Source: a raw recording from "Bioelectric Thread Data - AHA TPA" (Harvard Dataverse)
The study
The authors make fibrin threads seeded with human iPSC-derived cardiomyocytes, meant to carry excitation between pieces of heart tissue. This dataset was collected to test delivering such threads as sutures into an isolated, perfused healthy rat heart; the one heart received three sutures in turn.

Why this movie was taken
It is one of two similar recordings testing the voltage dye RH237 alone, inferred from the log to precede suturing, so no thread is present. The left ventricle is filmed. Left panels are raw grey, right panels change (black-purple-orange-pale yellow). Top: 580 nm emission, dF/F 0-2.7%, brightening inferred to be depolarisation. Bottom: 520 nm, dF/F 0-2.5%, probably only background fluorescence. Camera order is inferred and the cameras are not registered. No stimuli on the recorded trigger channel; use of a contraction blocker is not recorded. The whole recording is shown: 409 frames of 5 ms (averaged from 1 ms), 0-2.04 s; scale unknown. Limits: the dye signal is very dim; the vertical line at top is a sensor artefact; change is against a running 0.4 s baseline, lightly smoothed and damped in dim areas; motion is not corrected, so flicker at edges and texture can be movement.

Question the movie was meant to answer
With RH237 alone, is any electrical activity of the unpaced heart detectable in either camera, and if so, when and where?

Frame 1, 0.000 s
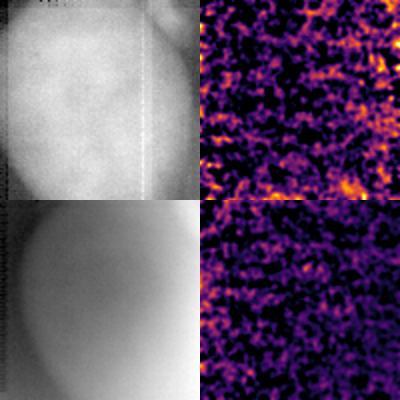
The left ventricle of an isolated rat heart fills the view, kept alive by perfusate driven backward into the aorta and through the coronaries. With no pacing recorded, any beat would normally begin in the sinus node and reach the ventricle through the AV node and Purkinje network. Ventricular myocytes then fire as sodium channels open, and gap junctions pass current from cell to cell. In other rat hearts, a wave crosses this much wall in roughly 10-20 ms, only a few frames here, and repolarisation follows within about 100 ms; isolated hearts often beat about every 0.2-0.3 s.

RH237 sits in the myocyte membranes and shifts its spectrum with voltage, so a beat should brighten the 580 nm band across the wall, while the 520 nm band probably carries only background. The recording asks whether this dye alone reveals the heart's own rhythm.

At this moment the ventricle shows no resolvable activation: the 580 nm change is scattered speckle with no front or wall-wide rise. The stronger patches toward the ventricle's margin could be noise or wall movement as easily as depolarisation. The 520 nm speckle is weaker and equally unorganised. One frame cannot separate a resting ventricle from a signal below the noise.

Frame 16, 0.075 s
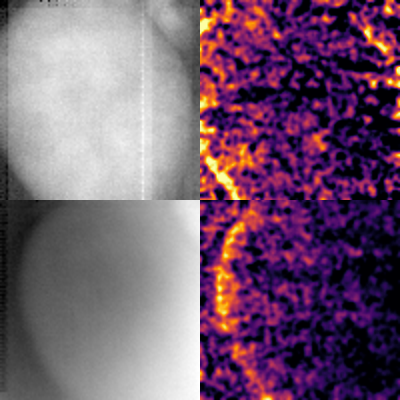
The heart is swinging as a whole, and no beat is visible in the ventricle. From about 0.05 s its outline strengthens in both cameras, and by 0.075 s the side away from the neighbouring tissue shows a continuous bright rim, with a streak at the cleft opposite. A rim tracing the heart's edge, shared with the 520 nm band, fits brighter tissue shifting over darker surroundings; depolarisation should instead fill the wall at 580 nm.

Contraction would draw opposite edges of the ventricle toward each other. Here both edges, and the texture of the wall between them, move the same way, away from the neighbouring tissue. That is displacement of the organ, as a heart hanging from its aortic cannula can do under perfusion, more than shortening of its myocytes. A smaller contractile part could be hidden within it.

The wall does brighten faintly and diffusely on that side around 0.04-0.05 s at 580 nm, but 520 nm rises somewhat there too, with no travelling front, so I cannot call it activation.

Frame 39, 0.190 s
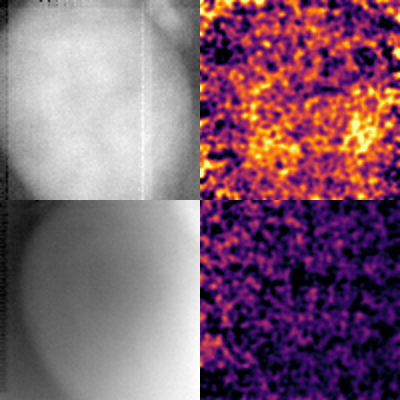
The heart has probably fired from atrium to ventricle. The neighbouring tissue, probably an atrial appendage, brightens at 580 nm for about 15 ms around 0.150 s while the ventricular wall stays at speckle. The wall then rises across most of its width by 0.190 s, some 40 ms later, with 520 nm low. Atrial myocytes firing first, followed by a pause while the AV node conducts slowly, predict this order; in anaesthetised rats the PR interval is near 60 ms (PMC8016255). A lamp fluctuation should reach both tissues at once. One noisy atrial rise is still thin evidence.

Within the ventricle, the rise is strongest low beside the neighbouring tissue and in the middle of the wall, while the far side is still nearly dark. Sodium current passing through gap junctions has probably not yet excited that side. The dimmer strip between the two bright areas may simply give a weaker signal, so they need not be separate Purkinje entry sites.

The heart's rim persists through about 0.150 s and weakens by 0.170 s as the heart swings back. The wall-wide rise does not trace an edge, so movement does not explain it.

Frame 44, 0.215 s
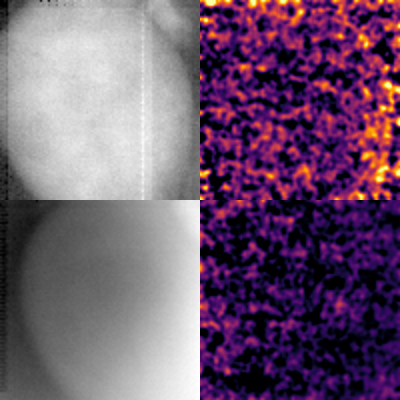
The left ventricle's probable action potential finishes spreading and repolarises. At 0.195 s the 580 nm rise reaches the side away from the neighbouring tissue, which was still dark 5 ms earlier, while the middle strip has already stopped rising. The far side therefore fires last, within the few milliseconds a rat ventricle needs to excite, though one beat at 5 ms per frame cannot exclude noise.

The signal falls steeply by 0.200 s, holds at 0.205 s, and is near speckle over most of the wall by 0.215 s; 520 nm stays low throughout. It is at half height for about 11 ms and down to a fifth about 23 ms after the upstroke. Rat epicardial myocytes repolarise this early because their transient outward potassium current is large: in isolated cells half repolarisation takes about 10 ms (PMC2862027). The brevity is what this layer should show.

The margin beside the neighbouring tissue stays bright. Both edges of the heart are shifting toward that tissue together, so this is mostly displacement of the whole heart, to which early shortening may add.

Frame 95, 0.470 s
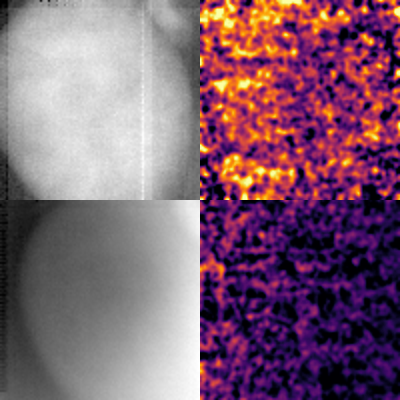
The heart has probably fired again, about 0.28 s after the first activation, a plausible rhythm for an unpaced rat heart. The neighbouring tissue, probably atrial, brightens weakly at 0.415-0.425 s while the ventricle is quiet. The ventricular wall rises about 45 ms later, repeating the first beat's order and delay, as excitation held up in the AV node should.

The ventricle does not rise all at once. At 0.465 s the middle and lower wall are bright, most strongly low beside the neighbouring tissue, while the upper wall and the far side lag. By 0.470 s the far side has caught up and is the brightest. Late firing of that side was also seen in the first beat, so conduction away from the neighbouring tissue gains support; straight-edged banding from the sensor blurs the boundary. At 520 nm only one margin rises weakly.

Between beats, the margin beside the neighbouring tissue stays bright through 0.300 s and fades by 0.340 s, and a patch at the opposite lower edge appears at 0.385-0.430 s. Both edges move together through this change, so the heart is swinging back; relaxation may contribute but cannot be separated.

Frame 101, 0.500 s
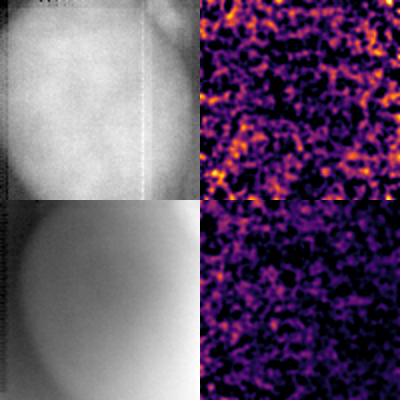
The left ventricle's second probable action potential completes its spread and repolarises. At 0.475 s the side away from the neighbouring tissue reaches its peak, while the lower wall beside that tissue, bright 10 ms earlier, is already dimming. The myocytes that fired first are recovering as the last ones peak, which is how a conducted wave should look.

The wall drops by 0.480 s, then declines unevenly to scattered speckle by 0.500 s, with the lower part of the far side among the last to dim, as later activation would predict. A weak 520 nm rise along that margin suggests movement adds a little to its brightness.

The signal is at half height for about 16 ms and down to a fifth by about 30 ms, and the two peaks are 0.28 s apart. The repetition strengthens the case for a spontaneous rhythm near 210-220 beats per minute, and the fast fall fits early potassium-driven repolarisation.

By 0.500 s the wall has shifted slightly toward the neighbouring tissue, possibly calcium-triggered shortening, but the shift is close to the noise.

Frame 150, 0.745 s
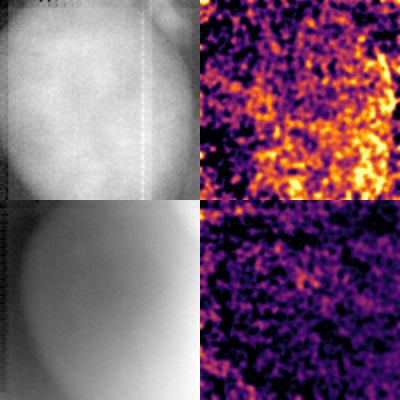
The heart has probably fired a third time, again atrium before ventricle. The neighbouring tissue brightens at 0.695-0.700 s, a brief rise weaker than the first beat's, and the ventricular wall follows about 45 ms later, by 0.745 s, while 520 nm remains mostly low. This keeps both the 0.28 s rhythm and the delay that slow AV-nodal conduction would impose. The wall was near speckle level for most of the interval, as expected if its myocytes were resting between beats.

The rise is strongest low beside the neighbouring tissue, and the far side is still dark, especially its lower edge. The second beat began in the same low region and reached the far side last, so this looks like the same wave caught partway across. The repeated early region could be where Purkinje fibres deliver excitation to this part of the wall, though the view may cut off an earlier site.

The margin beside the neighbouring tissue was already brightening by 0.705 s, too early and slowly for a ventricular upstroke. Both edges of the heart are drifting toward that tissue, so movement adds to the brightness along that margin, though not to the rise across the mid-wall.

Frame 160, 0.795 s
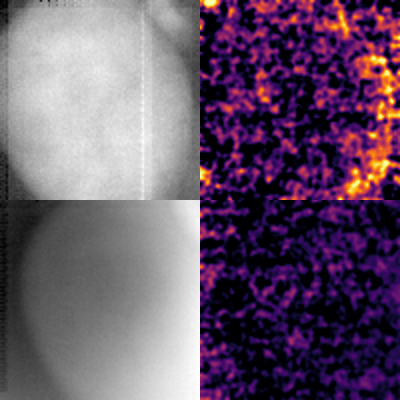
The left ventricle's third probable action potential spreads to the rest of the wall, peaks and repolarises. At 0.745 s the lower wall beside the neighbouring tissue led and the far side was dark; by 0.750 s the 580 nm rise covers nearly the whole wall, including that side, while 520 nm stays low. At 0.755 s the far side remains bright while the mid-wall is fading. Gap-junction conduction should cross the wall in about this time, and a lamp flicker should brighten it all at once, so a conducted front is the better reading. Where it starts remains uncertain, since the earliest region lies near the edge of the view and movement adds to that margin.

The signal falls sharply by 0.760 s and is mostly speckle by 0.770 s, again the early repolarisation expected of rat epicardium. Peaks near 0.195, 0.475 and 0.750 s are 0.275-0.28 s apart, as a steady intrinsic pacemaker near 216 beats per minute would produce.

The margin beside the neighbouring tissue stays bright to 0.795 s. The opposite edge of the heart has moved the same way, inward, so the whole heart is displaced toward that tissue; shortening may add to it.

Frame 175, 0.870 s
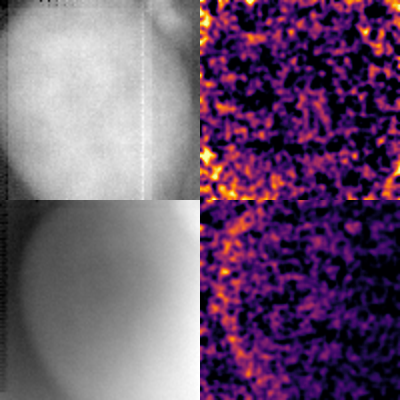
The left ventricle is electrically quiet after its third beat while the heart swings away from the neighbouring tissue. The margin beside that tissue stays bright through about 0.820 s and largely fades by 0.845 s. The opposite lower edge then brightens at 580 nm, and by 0.870 s a continuous rim follows that side at 520 nm. A signal that traces the heart's outline and appears in the supposed background band fits movement, not depolarisation.

Relaxation, with calcium pumped back into the sarcoplasmic reticulum, is due at about this time, but it should let opposite edges spread apart. Here both edges travel together, so most of the change is displacement of the organ, probably swinging on its cannula or pushed by perfusion. Any relaxation within it cannot be separated.

At 0.820 s the 580 nm signal rises faintly across the wall and is gone by 0.825-0.830 s. It is no larger than the speckle's usual frame-to-frame variation and off the beats' rhythm, so probably noise.

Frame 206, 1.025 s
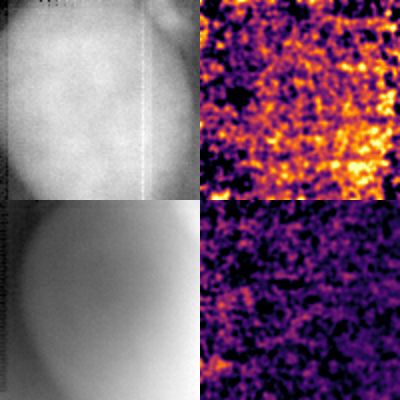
The heart has probably fired a fourth time, close to when the 0.28 s rhythm predicted. The neighbouring tissue brightens at 0.980-0.990 s while the ventricle is at speckle, then fades; the ventricular wall rises by 1.025 s with 520 nm low. An atrial rise has now come about 40-45 ms ahead of the ventricle four times. A light fluctuation cannot give two tissues different times, so this repeated delay is the best evidence yet that these are sinus or other atrial beats conducted through the AV node.

The ventricular rise is strongest low beside the neighbouring tissue, and the far side is still dark. This repeats the second and third beats, so excitation probably reaches the visible surface first in that region.

Before that, the rim opposite the neighbouring tissue strengthens to about 0.920 s in both cameras, then weakens and is gone by 1.025 s. It begins to weaken well before the atrial rise, and both edges travel together, so the heart's swing explains it better than a pull by the contracting atria.

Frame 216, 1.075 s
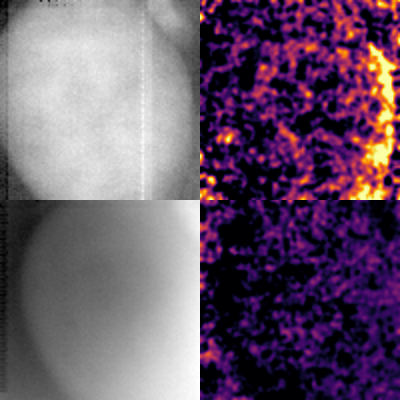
The left ventricle completes its fourth probable action potential, and its contraction probably begins. The 580 nm rise reaches the far side by 1.030 s, 5 ms after the lower wall beside the neighbouring tissue, and by 1.035 s the mid-wall is already dimming. Late excitation of the far side has now appeared in all four beats, so conduction away from the neighbouring tissue is likely, at a few milliseconds for the visible wall. The signal is still widespread at 1.040 s, faint by 1.050 s and near speckle by 1.060 s, fitting early potassium-driven repolarisation. This peak, near 1.030 s, keeps the 0.28 s rhythm.

As the wall signal fades, the margin beside the neighbouring tissue sharpens into a continuous rim that persists to 1.075 s. Both edges of the heart move toward that tissue, one darkening as the other brightens, so this is mainly the whole heart swinging. The excursion is the largest so far and quickens after the upstroke, so calcium-triggered shortening may be adding to a swing already under way.

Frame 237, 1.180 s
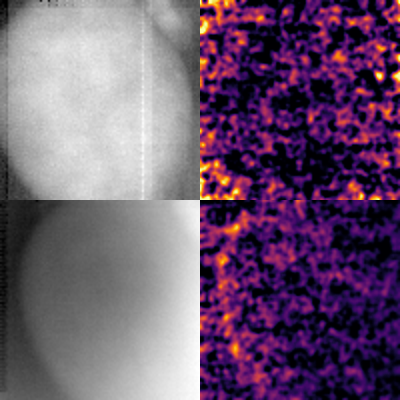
The left ventricle shows no new beat while the heart swings back from its largest displacement. The rim beside the neighbouring tissue stays strong through about 1.110 s, weakens by 1.130-1.145 s and is essentially gone by 1.180 s. The opposite margin brightens at 520 nm by 1.160 s and forms a continuous rim by 1.180 s, with a patch at the lower edge at 580 nm.

Contraction and relaxation fall within this time, because calcium keeps the myofilaments engaged well after the membrane repolarises. They should make the ventricle narrow and then widen, however, and here both edges travel the same way. The delay also does not follow the beat: the opposite rim forms about 150 ms after this voltage peak, against about 120 ms after the third. A swing with its own period explains a drifting delay better than calcium handling does.

A faint 580 nm rise near the margin at 1.160 s is gone by 1.180 s and falls well before the next beat predicted near 1.31 s, so I do not read it as activation.

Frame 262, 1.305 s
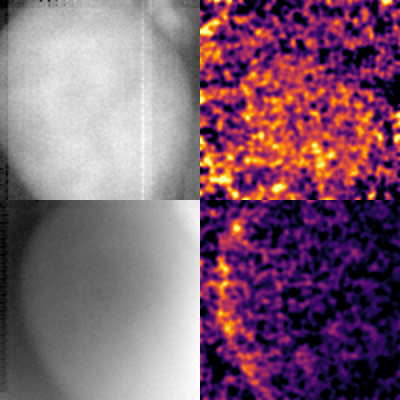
The heart has probably begun a fifth beat, close to when it was due. The neighbouring tissue brightens at 1.260-1.270 s while the ventricular wall is quiet, and the wall, still near speckle at 1.285 s, rises across its middle and lower part by 1.305 s without a matching rise at 520 nm. The atrium again leads by about 40 ms, so conduction through the AV node remains the best explanation.

The lower wall beside the neighbouring tissue is the brightest part of the ventricle, the middle follows, and the upper wall and far side lag apart from the rim itself. That is the order of the earlier beats, so the same region of the surface is probably excited first each time.

Between beats, the opposite rim is strong from 1.200 to 1.265 s in both cameras, without a wall-wide rise, so movement alone does not produce the beat signal. The rim weakens from 1.285 s but is still present at 1.305 s. It marks the heart's swing, which passes its limit near 1.26 s without regard to the beat about to start.

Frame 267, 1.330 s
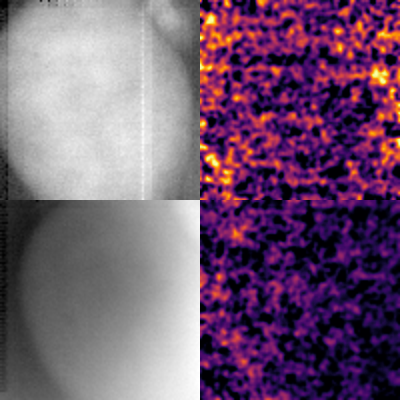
The left ventricle's fifth probable action potential peaks at 1.310 s and then repolarises, keeping a rhythm near 215 beats per minute. The 580 nm rise, strongest in the middle and lower wall at 1.305 s, reaches the upper wall and the side away from the neighbouring tissue at 1.310 s. By 1.315 s the mid-upper wall is dimming, while that far side and the lower wall stay raised; most of the wall is near speckle by 1.325 s. Late activation of the far side repeats the earlier beats, as conduction from a recurrent early region would. A 520 nm rim runs along that side, so movement probably adds to its brightness, but the same lag appeared in beats without a rim there.

The rim persists through 1.315 s and is much weaker by 1.330 s, when a bright patch appears near the opposite margin. Both edges are moving toward the neighbouring tissue, so the heart is swinging back; the first calcium-driven shortening could add to it.

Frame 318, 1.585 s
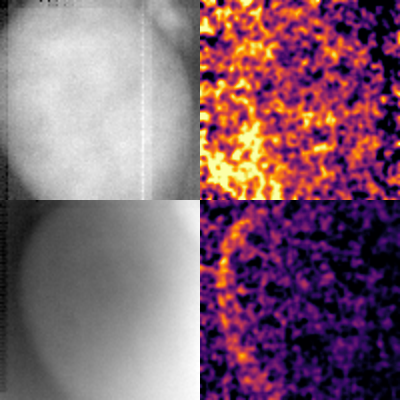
The heart has probably fired a sixth time, on its 0.28 s rhythm. The neighbouring tissue brightens at 1.540-1.545 s and the ventricle follows about 35-40 ms later: its wall is still near speckle at 1.575 s, rises in the middle and lower part by 1.580 s, and is bright across most of its width by 1.585 s. At 520 nm only a rim rises. The consistent atrial lead continues to favour AV-nodal conduction.

At 1.580 s the rise is strongest beside the neighbouring tissue and weak on the far side. By 1.585 s the lower far side is the brightest part, as the last myocytes reach their peak. The pattern that looked different in single frames is therefore the same wave seen a few milliseconds later, though the strong rim on the far side adds some brightness.

Before this, the margin beside the neighbouring tissue stays bright from 1.370 to 1.460 s and largely fades by 1.500 s, and the opposite rim appears by 1.540 s, strengthening into this upstroke. It comes much later after the peak than in earlier beats. Contraction and relaxation should hold their delay from beat to beat, so this is mostly the heart swinging on a rhythm of its own.

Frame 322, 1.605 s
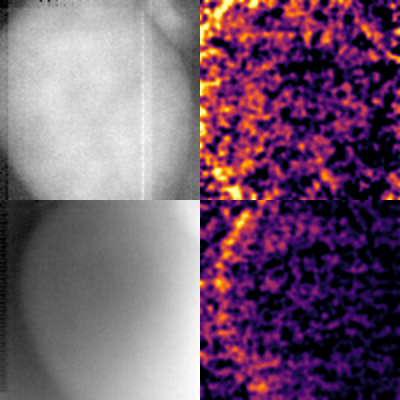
The left ventricle's sixth probable action potential peaks around 1.585-1.590 s and then repolarises. At 1.590 s the 580 nm rise is still widespread, but it has strengthened in the upper wall on the side away from the neighbouring tissue while the lower wall beside that tissue is already dimming. The upper far wall therefore peaks last, about 10 ms after the rise first appeared beside the neighbouring tissue, which fits a wave crossing from low on that side.

The mid-wall falls sharply by 1.595 s and is mostly speckle by 1.605 s, the same early, probably potassium-driven repolarisation. A peak 0.275-0.28 s after the fifth keeps the rhythm near 215 beats per minute.

The far side stays raised to 1.605 s. Late activation explains part of this, but a 520 nm rim persists there throughout, so wall position probably accounts for the rest. A faint streak appears at the cleft by 1.605 s, while the heart's edges have barely moved, so I would not read it as contraction.

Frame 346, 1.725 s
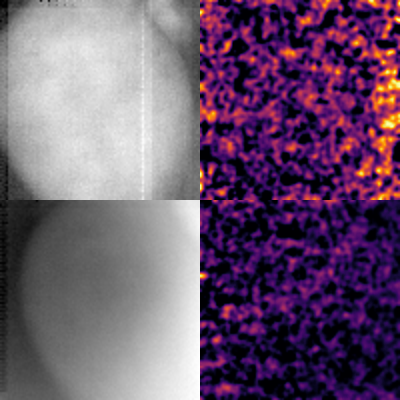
The left ventricle is electrically quiet after its sixth beat while the heart swings toward the neighbouring tissue. Its wall has fallen to speckle at 580 nm by 1.625 s, and no wall-wide rise follows. The rim opposite the neighbouring tissue persists at 520 nm to 1.645 s, weakens by 1.665 s and is gone by 1.725 s, while the margin beside that tissue brightens from about 1.700 s and is strongest at 1.725 s.

This swing builds more than 100 ms after the voltage peak; after the fourth beat it came within about 40 ms. Calcium-driven shortening should keep a steadier delay, and it should narrow the ventricle, whereas both edges move together. The heart is probably swinging on its cannula at its own rate, slower than the beat.

A swing with a different period cannot produce evenly spaced 580 nm rises, so movement is an unlikely cause of the beat signal. It also means contraction must be looked for as a smaller motion within the swing.

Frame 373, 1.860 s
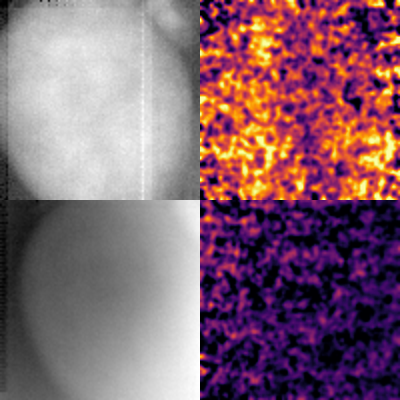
The heart has probably fired a seventh time, where the 0.28 s rhythm predicts. The neighbouring tissue brightens at 1.810-1.820 s, its clearest rise of the recording so far, while the ventricle stays at speckle. The ventricle follows about 40 ms later, rising in its lower wall by 1.855 s and across nearly all of it by 1.860 s, with 520 nm low. An atrial rise has preceded every ventricular one, so atrial pacing of the ventricle through the AV node explains both signals; a light fluctuation would have to reach two tissues at two different times.

At 1.855 s the rise is strongest low beside the neighbouring tissue and the far side is still dark; at 1.860 s the far side is the brightest. This is the order of the six earlier beats. The dimmer strip in mid-wall rises early but never as far, so it is probably a patch of weaker signal rather than a gap between two entry sites.

The margin beside the neighbouring tissue stays bright from 1.725 s, about 140 ms after the sixth peak, and thins by 1.840 s. Its last three appearances are 0.33-0.36 s apart, slower than the beats, as expected of the heart's own swing.

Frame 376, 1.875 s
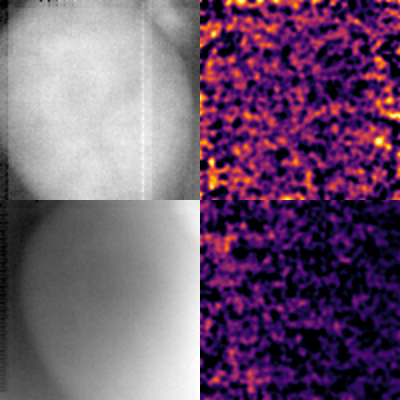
The left ventricle's seventh probable action potential peaks near 1.860 s and then repolarises. By 1.865 s the 580 nm rise has dropped steeply, least on the side away from the neighbouring tissue, which fired last; it pauses at a modest level across the middle and lower wall at 1.870 s and is mostly speckle by 1.875 s. The 520 nm band shows only a weak patch along one margin.

The seven peaks average about 0.28 s apart, or 216 beats per minute, and vary by only a few milliseconds, as regular as an intrinsic pacemaker. Their shape fits too. Averaged over the beats, the signal is at half height for about 14 ms and falls to a fifth by about 26 ms. Isolated rat epicardial myocytes reach half repolarisation in about 10 ms and 90% in about 46 ms (PMC2862027), because transient outward potassium current is largest in that layer. A steep fall followed by a low tail that soon sinks into the noise is therefore expected here.

The uneven fading cannot establish a repolarisation sequence, and short streaks beside the neighbouring tissue probably reflect wall movement.

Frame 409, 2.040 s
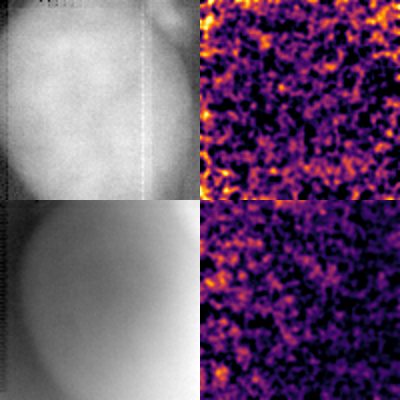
The left ventricle shows no eighth activation before the recording ends, as expected if its next beat is due near 2.14 s and the atrial rise before it near 2.09 s. Patchy 580 nm changes come and go, but none becomes a brief rise across the whole wall.

The heart swings away from the neighbouring tissue: a 520 nm rim forms on that side from 1.900 s, is strongest near 1.960 s and has largely faded by 2.040 s, with the lower edge brightening at 580 nm. It begins about 40 ms after the seventh peak, against 150 ms after the fourth, and its last four peaks are 0.33-0.37 s apart. The swing therefore runs at about 2.7 Hz, against 3.6 Hz for the beat.

Contraction is not absent. Within the swing, a smaller displacement toward the neighbouring tissue keeps the rhythm of the beat and is greatest about 30-60 ms after each upstroke, and the 520 nm wall dims by about 0.1% at the same delay after all seven beats. Calcium-driven shortening would do both. With the atrial rise that precedes each ventricular one, this makes the seven 580 nm rises very probably an intrinsic rhythm near 216 beats per minute, conducted from the atrium. An ECG would settle it.

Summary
In the rat heart the sinus node normally fires the atria, the AV node delays the impulse, and sodium current and gap junctions then excite the ventricular wall within a few of these frames; potassium currents repolarise it and calcium release shortens it. RH237 in the membranes appears to report much of this sequence. In this unpaced heart, the 580 nm signal rose by about 1.7% across most of the left ventricle seven times, peaking near 0.195, 0.475, 0.750, 1.030, 1.310, 1.585–1.590 and 1.860 s. The spacing is 0.278 s, or 216 per minute, varying by only a few milliseconds. About 45 ms before each ventricular peak, the neighbouring tissue, probably an atrial appendage, brightened briefly on its own. Each ventricular rise began low beside that tissue and reached the far side last, about 5 ms later. It fell to half in about 14 ms, which fits rat epicardium.

The heart also moved. The margin beside the neighbouring tissue and the opposite rim brightened in alternation, because both edges shifted together. This swing runs at about 2.7 Hz, out of step with the beat. A smaller movement within it follows each beat.

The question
Yes, at 580 nm. Ventricular activity is detectable seven times, best seen at 0.190–0.195, 0.465–0.475, 0.745–0.755, 1.025–1.035, 1.305–1.310, 1.580–1.590 and 1.855–1.860 s. The wall is near speckle between them, as at 0.500 and 2.040 s. Probable atrial activity is detectable before each, in the neighbouring tissue, near 0.150, 0.425, 0.700, 0.985, 1.265, 1.545 and 1.815 s; single rises are close to the noise, but these are its seven largest. Activation of the visible ventricle runs from low beside the neighbouring tissue to the far and upper wall, though the true first site may lie outside the view. The earlier recording with the same dye shows the same rhythm, atrial lead and order.

At 520 nm no single beat shows a wall-wide rise; the rims are movement. Averaging the beats leaves a trace rise under 0.1%, perhaps dye light, followed by a dip of about 0.1% that probably comes from contraction. No ECG confirms the rhythm, but a light fluctuation in the 580 nm path cannot explain two tissues rising at different times.

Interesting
First, this dim dye may show AV conduction. The 45 ms lead is somewhat shorter than the PR interval of about 60 ms in anaesthetised rats (PMC8016255), as expected if this atrial tissue fires some time after the P wave begins. I am fairly confident of the order, less of the tissue's identity. An atrial electrode would confirm it, and slowing the AV node with adenosine should lengthen the gap without changing either signal's shape.

Second, the swing is independent of the beat. In the other unpaced recordings of this heart before suturing it stays near 2.6–2.8 Hz while the beat interval ranges from 0.275 to 0.31 s, and in one it decays like a pendulum. The heart is probably swinging on its cannula, though perfusion could drive it. A contraction blocker should leave the swing and abolish the smaller beat-locked motion.

Third, the rises are brief for a biological reason. Rat epicardial cells half-repolarise in about 10 ms (PMC2862027), and a second voltage dye in this heart gives about 16–18 ms. Transient outward potassium current probably sets this, so 4-aminopyridine should prolong it. Aligned 1 ms maps, with pacing from each side, would test the direction: the order should reverse if it is conduction.

